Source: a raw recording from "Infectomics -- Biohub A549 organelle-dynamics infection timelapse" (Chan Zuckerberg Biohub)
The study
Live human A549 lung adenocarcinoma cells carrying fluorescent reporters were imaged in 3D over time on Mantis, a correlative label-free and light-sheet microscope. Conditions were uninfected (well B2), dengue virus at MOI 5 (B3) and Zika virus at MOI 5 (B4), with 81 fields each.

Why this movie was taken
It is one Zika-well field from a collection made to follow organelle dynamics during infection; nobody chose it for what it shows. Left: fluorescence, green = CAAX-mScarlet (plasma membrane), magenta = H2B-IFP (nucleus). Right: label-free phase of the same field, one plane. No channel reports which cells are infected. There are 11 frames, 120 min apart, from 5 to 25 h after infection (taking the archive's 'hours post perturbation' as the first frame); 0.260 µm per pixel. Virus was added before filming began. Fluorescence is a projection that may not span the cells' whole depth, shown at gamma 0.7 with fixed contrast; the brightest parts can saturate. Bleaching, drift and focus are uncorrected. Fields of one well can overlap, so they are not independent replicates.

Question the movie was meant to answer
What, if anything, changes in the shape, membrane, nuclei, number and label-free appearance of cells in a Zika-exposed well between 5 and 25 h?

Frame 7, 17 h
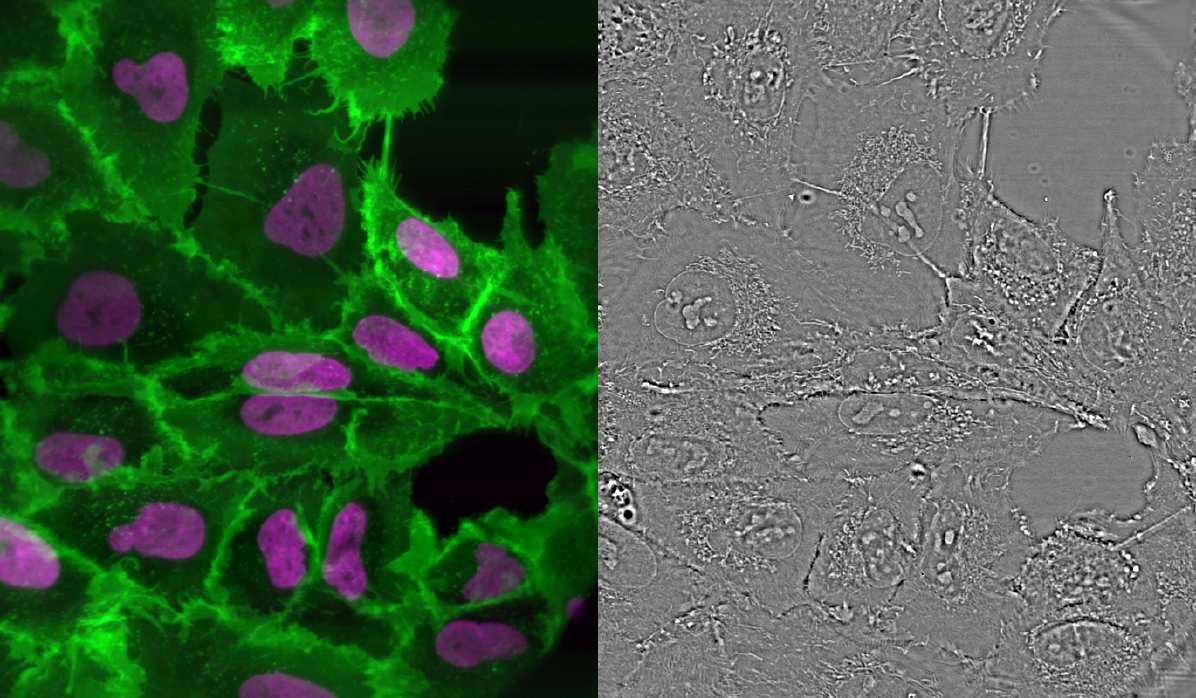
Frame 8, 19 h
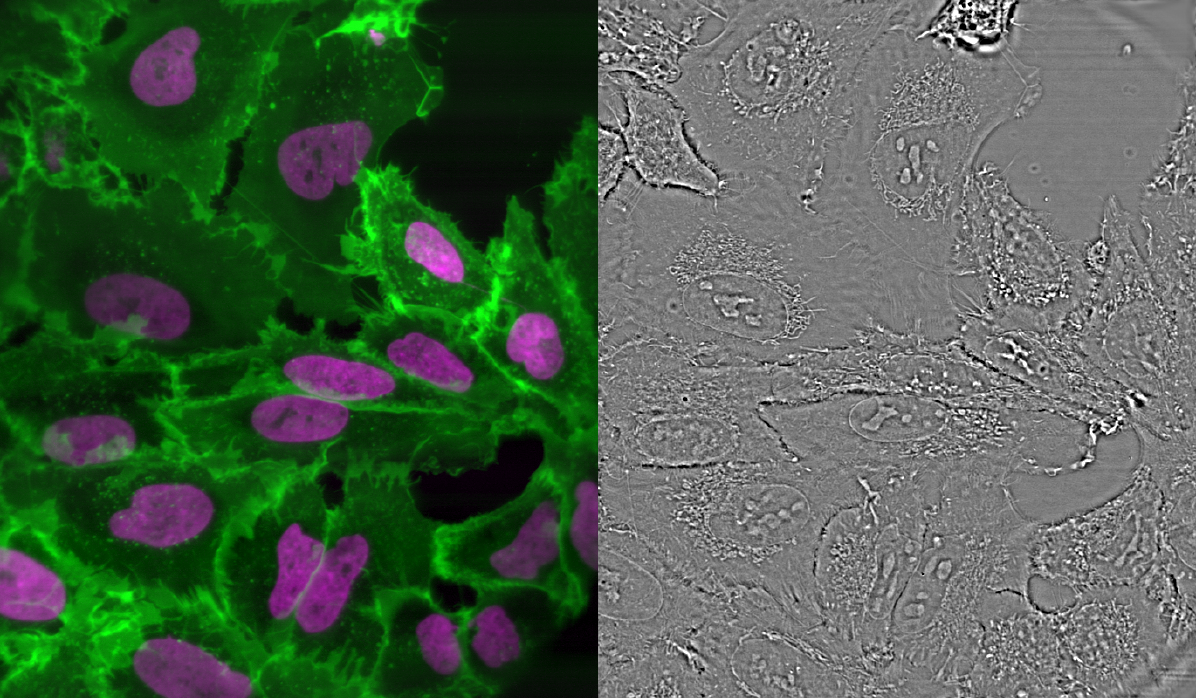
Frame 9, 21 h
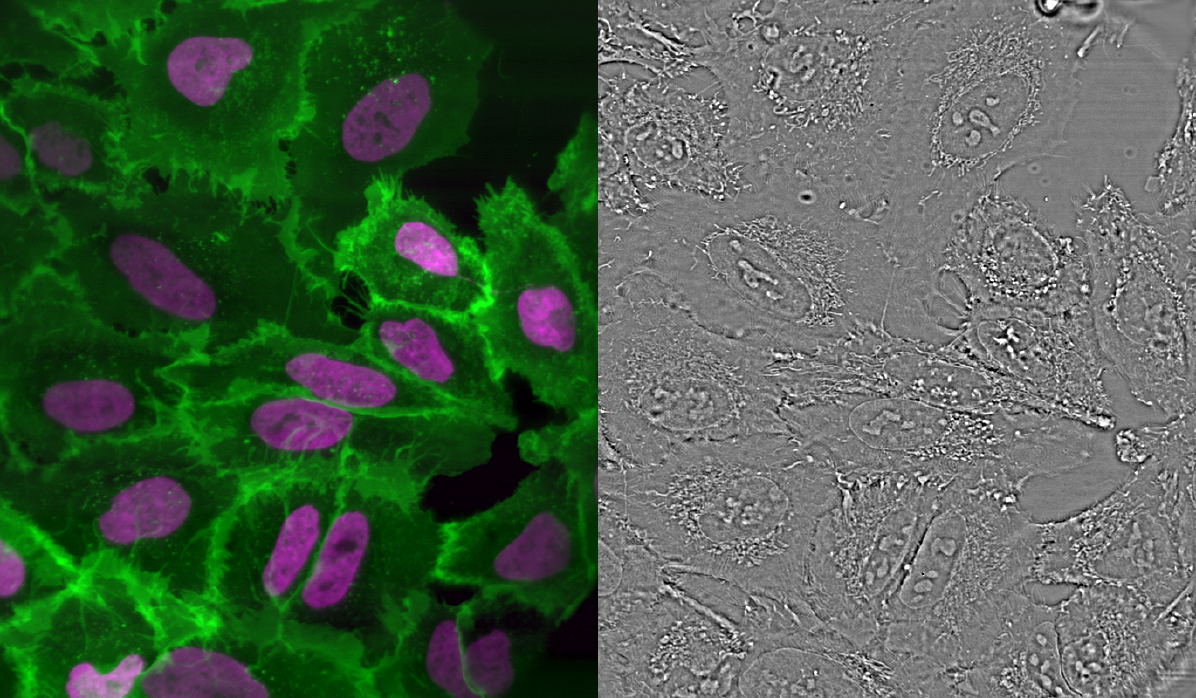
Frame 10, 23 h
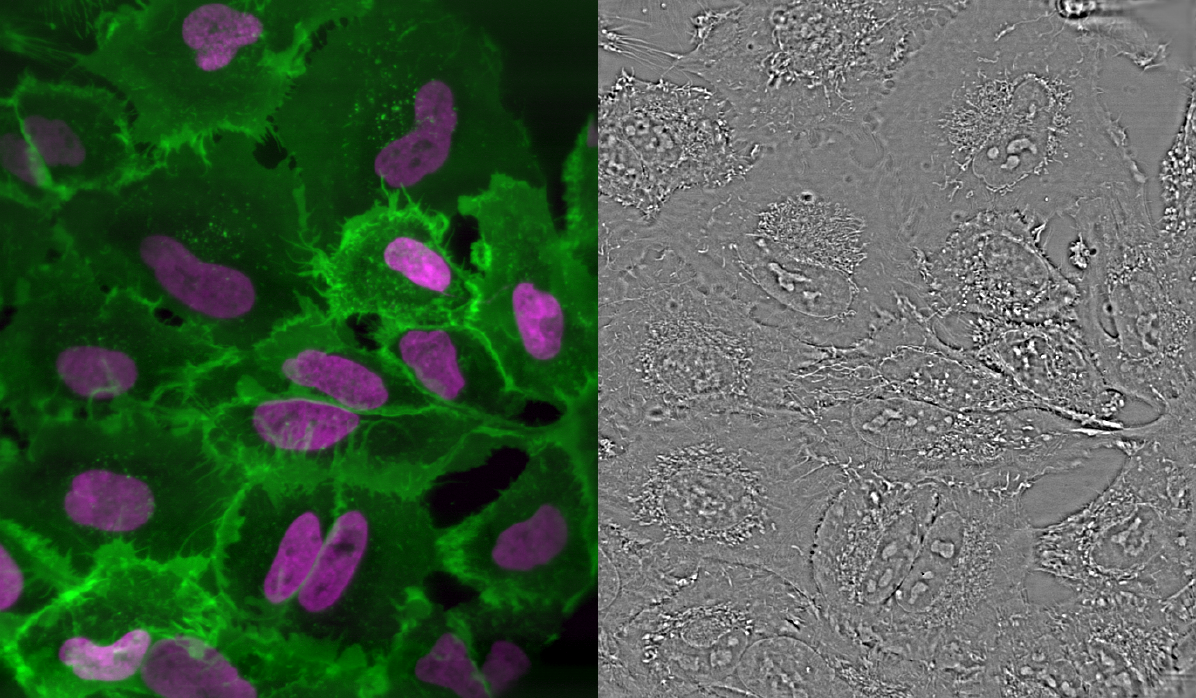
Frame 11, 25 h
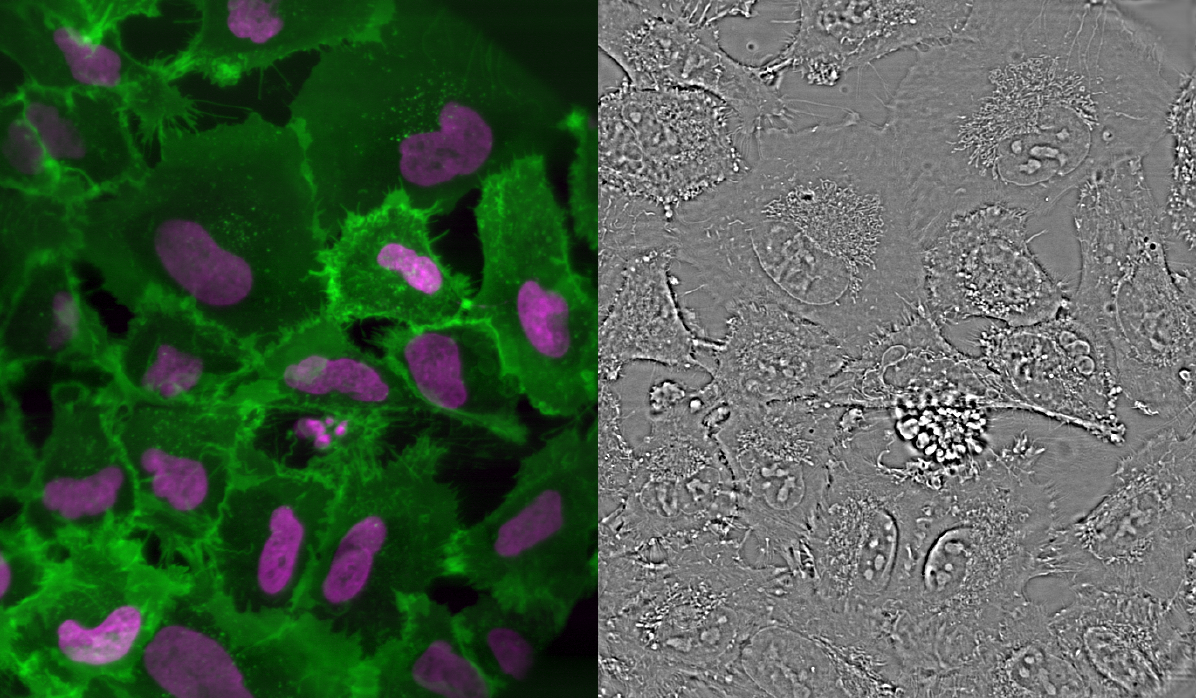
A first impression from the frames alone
One-sided organelle cluster precedes a kidney-shaped nuclear bend that faces it. Seen: phase granules and CAAX-mScarlet dots gather beside the nucleus from about 17 h. The nucleus is oval at 21 h, kidney-shaped at 23 h and still notched at 25 h, with the dots on its concave side. Known: centrosome-anchored organelles can indent nuclei, and Zika remodels perinuclear ER and cytoskeleton. Inference: the cluster may be pressing on the nucleus, as Golgi or endosomes around a centrosome or as a viral replication centre. Against a simple cause, the same nucleus bent and recovered at 11-17 h, and its notch at 19 h faced away from the granules. The cell was also spreading at 21-25 h.

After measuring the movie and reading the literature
Bent nucleus faces a long-standing organelle cluster
In one cell of a Zika-exposed well the nucleus was hollowed on the side of an organelle cluster in 8 of 9 dented frames by eye (7 of 9 by automatic measure), but the cluster was there from the first frame and similar alignment occurs in uninfected cells, so the film does not tie the dent to the virus.

Said first: whether this cell is infected, what the cap consists of, and whether anything presses on the nucleus could not be tested. There is no viral, ER, Golgi or centrosome marker, no z-stack and one well per condition.

One large, flat cell in the Zika-exposed well has an oval nucleus at 21 h, a kidney-shaped one at 23 h and a notched one at 25 h. The hollow faces a one-sided cap of textured organelles and CAAX dots. That is real: concavity goes from 0.4 to 4.3 and 4.0 µm, and the notch lies 9° from the cap in both late frames. H2B in the hollow is 2% of the nuclear level and the phase outline agrees, although projection could exaggerate its depth.

The timing is not as described. The cap is beside the same nucleus at 5 h and as one-sided as later. The nucleus was bent earlier too, and the hollow faced the cap in 8 of 9 notched frames by eye, unblinded, or 7 of 9 automatically. At 19 h it did not: a narrow cleft faced a neighbour's edge. The cluster is a standing feature of the cell, so 'precedes' says little.

The uninfected well shows the geometry can arise without virus. Leaving out the focal cell and merged nuclei, notches tend towards the organelle-rich side in 41 Zika tracks (mean cosine 0.39, CI 0.19-0.58) and 24 uninfected tracks (0.37, CI 0.11-0.63). The result follows the image when it is rotated. It is modest: single fields other than the main one reach or cross zero, and at 5-13 h neither well shows it. In one uninfected flat cell the notch lay 0-25° from its cap from 17 to 23 h, but was shallower and less empty, and at 25 h its remaining notch pointed elsewhere.

Three measurements lean towards a viral contribution: the focal bend is deep, the main field is the most aligned (0.68), and late notches are commoner in Zika fields (26/61 tracks against 13/48, p = 0.11).

Both readings are in print. PMC8699624 describes a bean-shaped nucleus beside the Zika viroplasm at 24 h. PMC11647624 describes vimentin at nuclear concavities in uninfected cancer cells and its need in TGFβ-treated A549.

The best account is an ordinary, reversible dent beside a long-standing organelle cap, about 65% likely. A late viral deepening is not excluded. A bent nucleus facing a cap is not by itself a sign of infection.

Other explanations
1. Zika viroplasm deepening the bend at 23-25 h (about 25% as a contributor). For: PMC8699624 reports a viroplasm beside a bean-like nucleus at 24 h; late notches ≥5 px are commoner in the Zika fields (26/61 tracks against 13/48; ≥8 px 12/61 against 5/48, focal cell included); the main field is the most aligned. Against: p = 0.11 and 0.29, one well each; the geometry in this cell predates a mature viroplasm (23% of cells at 12 h in that paper); the cap looks like an open filamentous network. The deciding test, a viral antigen or ER stain, cannot be run here.
2. Spreading or a neighbour. For: spreading at 21-25 h and the 19 h cleft facing a neighbour edge. Against as the sole cause: the concavity faces the cap in 8 of 9 frames by eye. Probably an added factor.
3. Chance in one cell. 8/9 (eye) or 7/9 (automatic) within 45°; but frames of one cell are not independent, so the cell alone does not exclude it. The pooled result does, for late cells.
4. Artefact. Merged nuclei contaminated the first population count; a neck filter was applied and some merges may remain, including the deepest uninfected entries. Projection is discussed under observation details: it may exaggerate a notch, but cannot easily make the phase outline agree.

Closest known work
PMC8699624 (opened), nearest: by 24 h ZIKV gathers ER into a viroplasm beside the nucleus (79% of infected cells; 23% at 12 h) and 'the nucleus is typically distorted into a concave bean-like shape adjacent to the viroplasm'; centrosome and Golgi associate with it. Same: one-sided structure, facing concavity, hour. Differs: stained, infected cells (SNB19 among the lines); here A549, no markers, the cap present from 5 h and similar geometry in uninfected cells. What is left as new: only the live course in one unmarked cell.
PMC11647624 (opened): vimentin accumulates at the concave side of dysmorphic MDA-MB-231 nuclei; vimentin loss largely prevents TGFβ-induced dysmorphia in A549; nocodazole had no effect in MDA-MB-231. Differs: fixed cells, vimentin not organelles.
PMC3447744 (opened): HCMV kidney-shaped nucleus around a juxtanuclear compartment on an MTOC, dynein involved. Different virus.
PMC10754076 (opened): live ZIKV ER clusters converge perinuclearly in HeLa, independent of microtubules; a text search found no kidney shape or indentation.
PMC13517270 (opened): NS3 alone makes a compartment-like structure; no match for nuclear deformation terms.
PMC516025 (not opened; abstract opening only): cytoskeletal disturbance and nuclear shape in HL-60.

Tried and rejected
Whole-ring cap vector: dominated by neighbours' edges, replaced by a ring limited to pixels nearest the focal nucleus with clipped texture. First dot direction: contaminated by CAAX filaments, replaced. Unfiltered notches included touching nuclei; neck filter added. Late excess in the Zika well: p = 0.11 and 0.29. Early/late split on the filtered set: no alignment early in either well, alignment late in both; this limits any claim that notches face caps at all times. My earlier statement that the uninfected example is smooth at 25 h was withdrawn: it still has a 1.7 µm notch, away from the cap. Not tested: dengue, nuclear rotation, blinded scoring, z-stacks.

